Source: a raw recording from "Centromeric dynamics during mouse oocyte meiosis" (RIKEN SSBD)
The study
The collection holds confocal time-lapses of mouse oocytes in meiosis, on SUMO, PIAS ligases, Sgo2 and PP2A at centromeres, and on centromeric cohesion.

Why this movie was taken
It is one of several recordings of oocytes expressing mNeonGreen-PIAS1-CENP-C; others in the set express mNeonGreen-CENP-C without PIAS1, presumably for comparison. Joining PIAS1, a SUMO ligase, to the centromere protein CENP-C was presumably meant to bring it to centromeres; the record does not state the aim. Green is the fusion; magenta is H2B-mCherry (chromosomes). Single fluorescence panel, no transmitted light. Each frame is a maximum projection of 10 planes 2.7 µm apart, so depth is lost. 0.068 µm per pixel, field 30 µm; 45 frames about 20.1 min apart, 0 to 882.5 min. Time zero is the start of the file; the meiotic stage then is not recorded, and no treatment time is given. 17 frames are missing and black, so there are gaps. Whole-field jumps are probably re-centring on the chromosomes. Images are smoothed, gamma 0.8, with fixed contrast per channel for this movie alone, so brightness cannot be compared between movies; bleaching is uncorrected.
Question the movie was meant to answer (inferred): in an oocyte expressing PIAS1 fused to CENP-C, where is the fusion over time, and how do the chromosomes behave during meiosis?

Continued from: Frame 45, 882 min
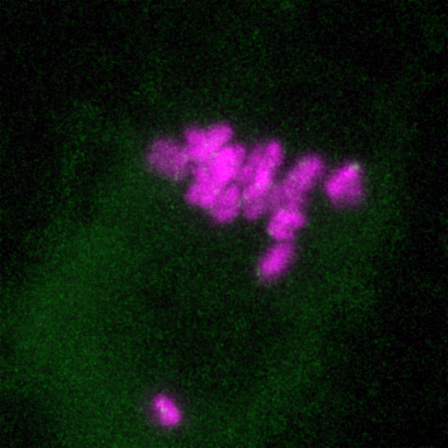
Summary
Meiosis I separates homologues joined by crossovers and arm cohesin; centromeric cohesin must hold sisters together until meiosis II. At 0-20 min the oocyte was apparently in prophase I, with chromatin around two probable nucleoli and PIAS1-CENP-C in clustered foci. By 60 min it had condensed its bivalents and resolved the fusion into about 30 mostly chromosome-end foci. From 80 to 140 min the bivalents formed a belt, centromeres inward and arms outward, probably around an unlabelled microtubule mass. They redistributed inward from 241 min, and several stretched along a shared axis at 401-421 min, which suggests biorientation although they remained scattered. By 461 min two chromosome sets had separated, so anaphase I began within a 40 min gap. The retained chromosomes stayed condensed, packed at 501 min, scattered by 542 min and regathered by 602 min for meiosis II. They approached a plate at 782 min, loosened and regrouped repeatedly, and were misaligned again at 882 min, with one chromosome stranded since about 722 min. No anaphase II occurred, consistent with metaphase II arrest.

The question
The movie answers this for localisation and only partly for behaviour. PIAS1-CENP-C is in clustered foci at 0-20 min, then at probable centromeres on bivalent ends or edges at 60-140 min, without clear spread along arms. Its foci fade steadily from about 80 min, to roughly a fifth of their 60 min contrast by 361 min, while cytoplasmic signal rises; faint points persist to 882 min. Chromosomes form a belt (80-140 min), congress incompletely (241-421 min), segregate (two sets at 461 min) and align unstably in meiosis II (642-882 min). Anaphase onset, equal segregation and sister cohesion are unresolved because of missing frames, cropped sets and projection.

Other recordings in the set help. Two further PIAS1-CENP-C oocytes also lose most focus contrast before or around anaphase I, whereas three CENP-C oocytes keep bright foci through their recorded meiosis I. In one CENP-C oocyte most bivalents were already stretched, with foci at opposite ends, by 241 min, when this oocyte's were not. Yet one PIAS1-CENP-C oocyte was also stretched by then, so the delay is not consistent, and so few oocytes cannot establish a PIAS1 effect on chromosome behaviour.

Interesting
1. The PIAS1 fusion progressively leaves centromeres, or is lost there, during prometaphase I, while the cytoplasmic pool does not fall. CENP-C alone keeps most of its signal over similar times, so bleaching alone is a poor explanation. Confidence in a fusion-specific fade is moderate to good; that ligase activity causes it is a guess, because expression level or turnover could differ. Test with z-resolved quantification, FRAP and a ligase-dead PIAS1-CENP-C.

2. Bivalents are still scattered at 421 min, yet two sets are widely separated at 461 min, possibly with dim bodies between them at 501 min. In other work the first division can proceed despite rare misaligned bivalents (PMC3898714), although a single bivalent can hold the checkpoint active in half-sized oocytes (PMC3220673). One CENP-C oocyte was also broadly spread 60 min before its sets were seen apart, so spread alone is not a PIAS1 defect. Confidence that anaphase preceded alignment is low, because rapid alignment could fall in the gap. Test with minute-scale imaging of tubulin, Mad2 and cyclin B.

3. One chromosome stays 10-12 µm from an unstable metaphase II plate. It lies in fusion-containing cytoplasm beyond a fusion-poor, possibly spindle, zone, so a chromosome near or beyond a spindle pole is more likely than polar body material. It may lack stable bipolar attachment or sister cohesion. Its persistence is well supported, but its origin and cause are uncertain. Test with spindle and membrane labels, cold-stable kinetochore fibres, and chromosome spreads stained for centromeres, Sgo2 and Rec8, across many oocytes and controls.

